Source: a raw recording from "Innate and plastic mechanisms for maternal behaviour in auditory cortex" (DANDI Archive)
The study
The authors imaged calcium in excitatory or inhibitory neurons of the auditory cortex of female mice while playing pure tones, recorded pup distress calls, or calls morphed to be faster or slower. They ask how much cortical sensitivity to pup calls is innate, and how experience with pups and oxytocin shape it.

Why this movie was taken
It is one of many recordings collected to compare responses across sounds, cell types and maternal experience; it was not chosen for what it shows. The mouse (C57BL/6) is a virgin female co-housed with a mother and litter. One grey panel shows in vivo two-photon imaging of right auditory cortex; a calcium indicator (name not recorded) in excitatory neurons brightens as calcium rises with firing. Calls with changed intervals between syllables were played, but sound times are not stored, so changes cannot be tied to a sound. The clip covers 58.62 s (230 frames, about 0.26 s apart; raw frames 86-319 of 1220). A centred running mean of 5 frames (1.3 s) and spatial smoothing blur fast events; fine flicker is photon noise. Contrast is fixed; motion and bleaching are uncorrected. Scale is not recorded; the view may be rotated or mirrored.

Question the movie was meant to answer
Do excitatory neurons in the auditory cortex of a pup-experienced virgin change their calcium signal while tempo-morphed pup calls are played, and if so, which cells and when?

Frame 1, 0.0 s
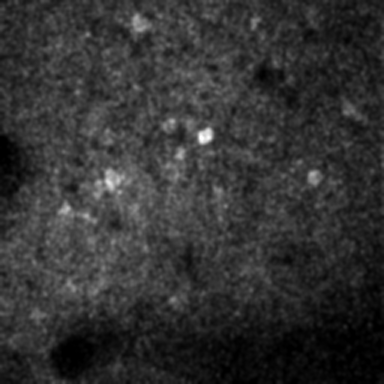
Excitatory neurons of the right auditory cortex fill this field, embedded in a felt of their own dendrites and axons. When such a cell spikes, voltage-gated channels let calcium into the soma, and the indicator brightens within a fraction of a second and then fades over roughly a second as pumps clear the ion, so brightness is a delayed, smoothed readout of firing. In auditory cortex generally, excitatory cells fire sparsely, and local inhibition, unlabelled here, sharpens which sounds and call rhythms drive them. The experiment asks whether this virgin, housed with a mother and pups, has cells that respond to calls with altered syllable timing.

At this moment few somata stand out from the dim, diffuse neuropil: one compact, very bright cell near the centre, a round moderate one some distance away, and an irregular bright cluster beside a fainter cell that appears to extend a short process, probably a dendrite. Most neurons are probably near resting calcium and blend into the neuropil. The large dark gaps at the edges are probably blood vessels, which hold no indicator or shadow the tissue below. One frame cannot separate active cells from those with heavy indicator expression or chronically high calcium; only later changes can.

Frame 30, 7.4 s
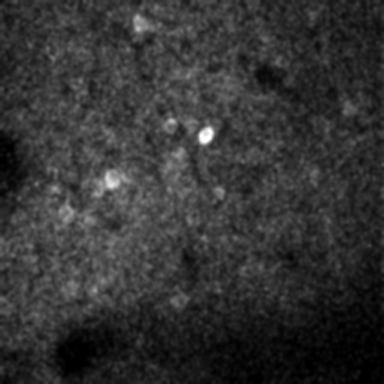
The round neuron standing apart from the others fired, fell quiet and then fired again more weakly. Its soma brightened further by about 1.3 s, stayed bright to 2.6 s, faded to a thin ring by 3.6 s and had almost merged with the neuropil by 4.9 s. It reappeared from about 6 s, peaked near 6.9 s at under half its first height, and is fading at 7.4 s. This fits two bursts admitting calcium, each followed by pumps and exchangers clearing it once spiking stopped. A slip out of focus is unlikely because other somata kept their brightness, and the small flickers in their outlines are no larger than photon noise would give. A call may have driven either burst, but so could spontaneous firing.

The very bright central cell stayed high and looks slightly brighter near 5.6 s. It partly exceeds the display range, so modest calcium changes in it would be hidden; sustained firing, chronically high calcium or heavy indicator could each keep it bright. The irregular cluster resolves into a ring-shaped soma, probably indicator-filled cytoplasm around a nucleus that excludes it, with no clear transient. The supposed dendrite nearby may include a neighbouring small body, since two rounded bodies appear there at 3.6 s.

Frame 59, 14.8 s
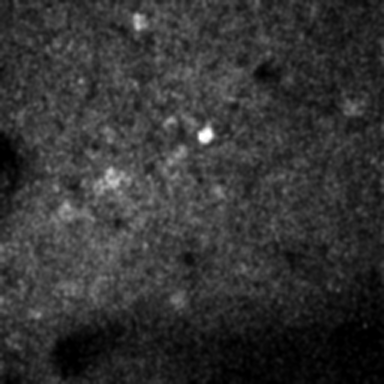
A small neuronal body beside the large dark gap, probably a vessel, fired and then recovered. It was barely distinguishable from neuropil at 7.4 s, faint at 8.7 s, among the brightest objects at 10.0 s, much dimmer by 11.3 s, and only a weak spot from 13.6 s. The quick rise and longer tail fit a burst of spikes admitting calcium, followed by slower clearance and indicator unbinding; a shoulder near 12 s suggests that a few later spikes prolonged the tail. It may be a soma cut off-centre or a thick dendrite in cross-section. Its neighbours did not brighten with it, which argues against a whole-field shift and fits sparse firing.

At almost the same time, near 10.2 s, a small tapered body at the far edge of the field, beyond the central cell, brightened more weakly for about 1.5 s. The two lie far apart, so a common input, perhaps a call, or coincidence could explain the match.

The central cell stayed bright throughout, favouring chronically high calcium or indicator over a brief response. The ring-shaped soma and the fainter tapering cell nearby vary in outline but not clearly in brightness, so neither shows a transient; the repeated point on the tapering cell revives the dendrite reading.

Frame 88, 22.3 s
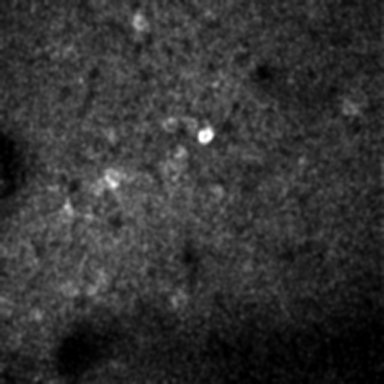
Two small neuronal bodies on opposite sides of the large dark gap, probably a vessel, fired at about the same time. The one beyond the gap is barely detectable at 17.2 s, peaks near 18.4 s, makes a small second rise near 21 s and is weak by 22.3 s; the near-side one peaks between 18.4 and 19 s and fades more slowly. A short burst of spikes in each would admit calcium quickly and clear it slowly. The near-side one lies exactly where the earlier responder did, so it is the same body firing again.

The isolated round neuron also fired twice more, weakly near 17.3 s and more strongly near 20.2 s, dropping to neuropil level between, at 18.4 s. The small tapered body at the field edge brightened again with that second burst, near 20.2 s. Four separate bodies thus became active within about three seconds while the remaining somata stayed level. Shared input, perhaps a call, could explain such clustering, and so could chance; local tissue movement could not easily do so, because the bodies are scattered and peak at different times.

Neither the central cell nor the ring-shaped soma shows a clear transient.

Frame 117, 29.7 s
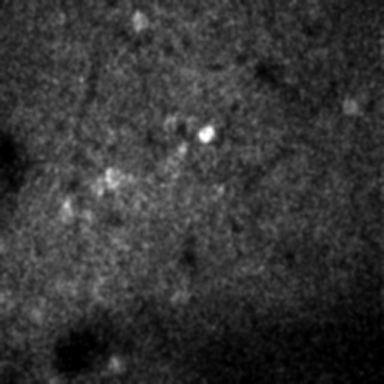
The small neuronal body on the near side of the large dark gap fired again, this time without its partner across the gap. It was barely above the neuropil at 23.6 s, bright by 24.8 s, brightest near 25.6 s, fading at 27.1 s and almost lost by 29.7 s. Brightness held for over a second suggests several spikes rather than one brief burst. Its partner brightens only at about 29.7 s, several seconds later, so the two do not always fire together, which weakens the earlier idea of a fixed shared drive.

The near-side body's position does not change, so it is one cell or process, and its peaks fall near 10, 19 and 26 s. Such spacing could reflect a repeating sound, but three events at unequal intervals of about 9 and 7 s, without sound times, cannot exclude spontaneous bursts.

The tapering cell now shows a triangular body with a dim interior, probably a pyramidal neuron with a dendrite leaving its apex. Neither it, the ring-shaped soma nor the central cell shows a clear transient.

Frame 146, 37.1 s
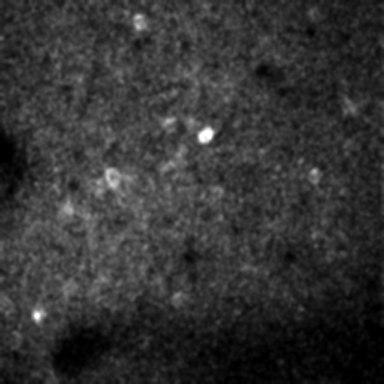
The small neuronal body on the near side of the large dark gap is firing again. It stayed close to neuropil level from 29.7 to 34.6 s, showed as a weak spot at 35.8 s and is among the brightest objects at 37.1 s, so calcium is probably entering during a new burst whose peak may not have been reached. This comes about 11 s after its last peak, with no event near 34 s, so a regular rhythm of roughly 8 s does not hold. Its partner across the gap peaked near 30.5 s, faded by 32.3 s and remains silent now, so the two again act separately.

Elsewhere, a very small, compact element beside the other dark gap, also probably a vessel, lit up sharply near 34 s and was gone by about 35.5 s. It is less than half the width of a soma, so it is probably a dendrite or axon seen end-on, filling briefly with calcium. A faint cell between the central cell and the ring-shaped soma also brightened modestly from about 30.5 to 33 s.

The isolated round neuron emerges again at 37.1 s, alongside the near-side body. Shared sound input could have driven both, but so could chance. The ring-shaped soma varies in outline without a transient.

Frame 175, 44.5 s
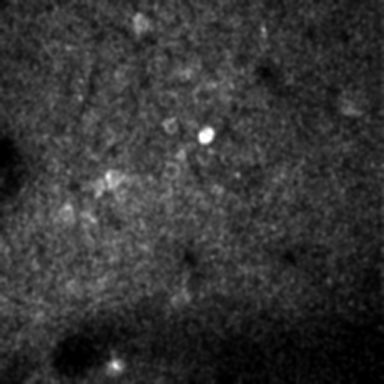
The small neuronal body on the near side of the large dark gap completed its burst and then fell quiet. It brightened further to a peak near 38.1 s, dimmed through 39.7 and 42.0 s, and had sunk into the neuropil by 44.5 s. The rise is faster than the fall, which lasts roughly five seconds; slow clearance of calcium with indicator unbinding, or a few late spikes, could each stretch that tail.

Its partner across the gap, near neuropil level at 43.3 s, is bright at 44.5 s, so it has probably just begun a burst. It again follows the near-side body, now by more than 6 s after a peak-to-peak delay of about 5 s in the previous cycle and near coincidence around 18 s. Such variable delays do not suggest a direct link between them, but a shared or separate sound cue remains possible.

The isolated round neuron peaked near 37.6 s and faded by 39.7 s, fitting a weak, brief burst with a faster fall than its neighbour's. The tapered body at the field edge brightened again near 41 s, on its own. The ring-shaped somata near the central cell show no brightness change beyond noise.

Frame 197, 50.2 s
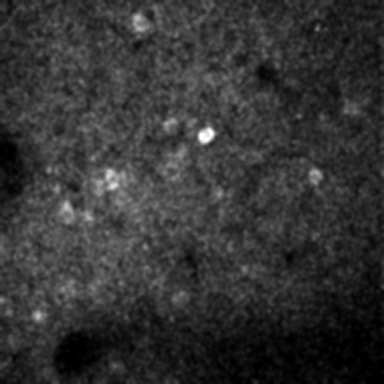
The isolated round neuron, well beyond the central cell on the side away from the ring-shaped neuron, has fired again. It was lost in the neuropil until about 49.1 s and is a distinct round body near its peak at 50 s, while its surroundings stay dim. That abrupt, local rise fits calcium entering during a new burst, and its unchanged position marks it as the neuron that fired at the start.

The two bodies beside the large gap again take turns. The far-side one peaked near 44.8 s, dimmed from 46.3 s and left only a trace by 48.4 s, as calcium was probably cleared. The near-side one then fired twice, weakly near 47.6 s and a little more strongly near 50 s. Most of its events recur irregularly, roughly 7 to 12 s apart, but these two came within 3 s, so a sound cue remains possible but untested.

A steadily visible soma at the field edge beyond the central cell brightened by about half near 47.6 s, and a ring-shaped soma next to the central cell did so near 48 s. Modest calcium events could explain both. The central cell's middle dims at the same time, from about 46.8 to 47.9 s, so a brief shift in depth cannot be excluded.

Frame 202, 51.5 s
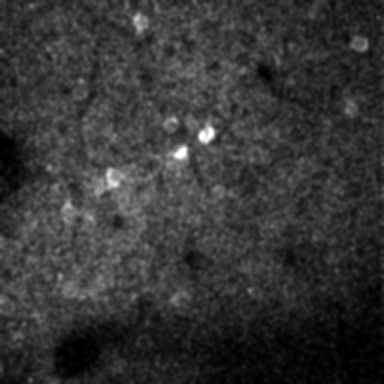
A neuron tucked between the central cell and the ring-shaped soma has begun a strong burst. It was a faint patch at 50.2 s, brightened modestly through 51.2 s, then jumped at 51.5 s to nearly match the central cell. Rapid calcium entry during several spikes would explain so steep and local a rise.

A distant soma also emerges, first visible near 50.9 s and clear at 51.5 s as a ring around its dim, probably nuclear, centre. A very faint ring of the same size had been in the same place before, so the cell was already in the focal plane and its calcium has probably risen. Meanwhile, the isolated round neuron faded by about 51 s, in the same one-second fall as its earlier events, so this was a brief calcium event. The near-side body by the large gap also faded into the neuropil by 51.2 s.

Stationary cells and vessel edges keep their sharpness and brightness, so a change of focus poorly explains these opposite, local changes. Two neurons switching on as two others fall quiet fits separate inputs or different sound cues; whether a call drove any of them remains unknown.

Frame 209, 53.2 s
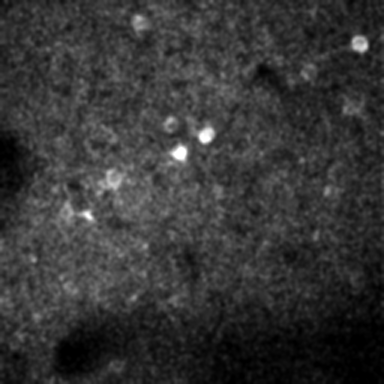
The neuron between the central and ring-shaped cells has kept its calcium high, so the jump at 51.5 s began a sustained burst. Its soma stays among the brightest through 53.2 s, at the top of the display range, so its true peak is unknown. A thin process, probably a dendrite, points from it toward the ring-shaped cell until about 52.7 s, then fades while the soma stays bright; calcium clears faster from so thin a branch, with its large surface for its volume.

A small element beside the tapering, probably pyramidal, cell now brightens. It stays a weak spot through 52.2 s, then climbs steeply from 52.7 to 53.2 s, with a fine strand toward that cell. This could be a dendrite filling with calcium or a separate neuron clipped by the focal plane; the tapering soma does not brighten with it.

The distant ring-like soma also brightens progressively. A short process at the margin of the dim region peaks near 52.5 s, and by 53.2 s a ring-like soma near the distant one and another small body are rising too. So many scattered cells rising within two seconds, while stationary cells keep their contrast, fits a coordinated burst of activity better than drifting focus. A shared input, perhaps a sound, or a spontaneous network event could drive it.

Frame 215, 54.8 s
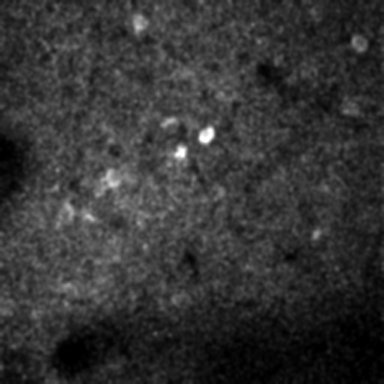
Several neurons that lit up after 51 s now dim together, mainly because their shared burst has ended and calcium is being cleared. The distant ring-like soma peaks near 53.8 s and falls to less than half by 54.8 s. The neuron between the central and ring-shaped cells stays at the top of the display range to about 54.3 s, then begins to fade to a smaller bright core. The element beside the tapering cell also fades, and a faint ring-like soma lying nearer the central cell than the distant one peaks near 53.8 s and drops to about a third.

These falls of about a second match those of the isolated round neuron and are only slightly faster than the initial drop in the near-side body by the gap, so they need no movement to explain them; long tails appear after its strongest events. A small neighbouring soma turns from ring to arc, but its total brightness hardly changes, and other stationary cells keep their contrast. A slight depth shift cannot be excluded, yet it would not make so many scattered cells brighten and dim while their neighbours stay level.

A small, separate body brightens last, peaking near 54.5 s, probably from firing that began later than the others.

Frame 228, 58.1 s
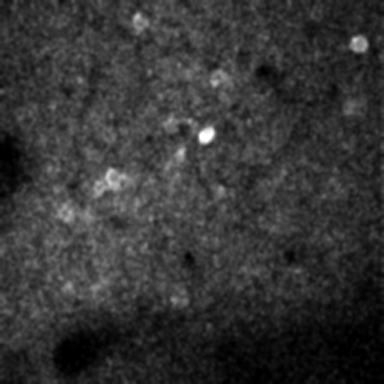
The neuron between the central and ring-shaped cells is recovering from its burst. Its soma dims steadily from 54.8 to 56.3 s, then lingers as a weak, elongated body still slightly above its level before the burst. This decline over several seconds fits calcium clearance with indicator unbinding after many spikes. The small separate body also fades, and is nearly lost by 57.1 s.

The distant ring-like soma does the opposite. It nearly vanishes by 56.3 s, reappears as a ring at 57.1 s and peaks near 57.9 s, while a faint ring-like soma beyond the central cell emerges at 57.6 s and peaks near 58.1 s. New firing in both, perhaps from a shared input, is the likelier reading, since both faint rings were present in the same places earlier and other cells do not change with them. The distant soma's dim centre becomes less distinct because its centre and rim brighten together, as expected in a strongly active, slightly blurred soma.

Across the clip, a few cells show sparse calcium events, mostly separate but clustered between about 51 and 55 s; without sound times, none can be assigned to a call.

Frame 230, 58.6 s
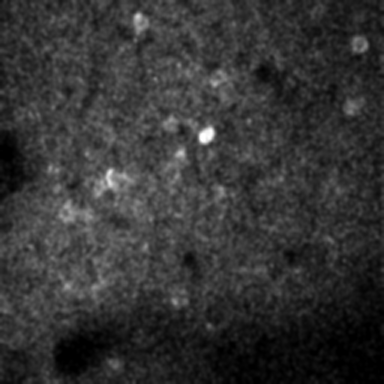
The distant ring-like soma is falling quiet again, and its calcium is probably being cleared. It dims from its peak near 57.9 s, still looks a nearly filled disc at 58.4 s and is a weaker ring with a dim, probably nuclear, centre at 58.6 s. This fall keeps roughly the pace of its first event, so it needs no shift in depth. The ring-shaped soma opens into an arc at the same time with little change in total brightness, so a small movement remains possible.

The faint soma beyond the central cell dims too, after a peak near 58.1 s. The two therefore rose and began to fall within about half a second of each other, which keeps a shared input possible, though one joint event cannot establish it. The far-side body beside the large dark gap emerges from 58.4 s, just where it fired before, so it is probably beginning another burst; the clip ends too soon to see its peak.

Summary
Excitatory neurons of the auditory cortex admit calcium when they spike and clear it over seconds, so their indicator signal is a delayed readout of firing. Here a few cells showed separate calcium events while most of the field stayed near the neuropil level. The isolated round neuron was bright at the start, faded by 4.9 s and fired again near 7, 17, 20, 37.6 and 50 s. Two small bodies on either side of a probable vessel also brightened repeatedly: the near-side one around 10, 19, 26, 38, 47.6 and 50 s, and its partner around 18, 30.5 and 45 s, with a last rise at 58.6 s. A small tapered body at the field edge brightened near 10, 20 and 41 s, and a tiny element by another vessel near 34 s. The clearest episode came between 51 and 55 s: a neuron between the central and ring-shaped cells jumped at 51.5 s and stayed high to about 54 s, a distant ring-like soma rose alongside it, and several other bodies followed. The central cell stayed bright throughout. Stationary cells and vessel edges kept their contrast, so large focal drift is unlikely; small depth shifts cannot be excluded.

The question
The movie answers this partly. Some excitatory neurons do change their calcium signal: the round neuron and the paired bodies repeatedly, and the neuron between the central and ring-shaped cells from 51.5 s, bright at 53.2 s and weak by 58.6 s. The distant soma rose twice, near 53.8 and 57.9 s. The central cell and ring-shaped soma show no clear transient, though the central cell exceeds the display range, which would hide modest changes. The movie cannot show that calls or their tempo caused any event, because sound times are missing. In another clip from this mouse, during unaltered calls, the same middle neuron also fired repeatedly, so its activity is not peculiar to altered tempo. One virgin without a comparison animal cannot show an effect of pup experience.

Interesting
1. The two bodies beside the gap brightened repeatedly with lags from near zero to almost 7 s. They may follow separate sound cues, different tempos or spontaneous activity. The repeated events are secure; their relation is not. Aligning traces to sound times, and comparing with silent periods, would test this.

2. Between 51 and 55 s, at least seven scattered bodies rose within about three seconds, more than elsewhere in the clip. A sound, arousal or a spontaneous network event could drive this. One was the element beside the tapering cell, which brightened without that soma; in another clip from this mouse it did so too. Isolated branch events are rare in apical tufts of layer 5 neurons in visual cortex (PMC6974354), so it may belong to another neuron. Sound times and fast volumetric imaging with a structural marker would test both.

3. The central cell stayed bright and mostly filled, its middle dimming clearly only near 47 s. In other work, indicator filling the nucleus accompanies prolonged expression and weaker responses (PMC9699699); here clipping and depth could mimic it. My confidence is low. A depth stack, a calcium-independent label and targeted electrical recording would separate expression, calcium load and firing.

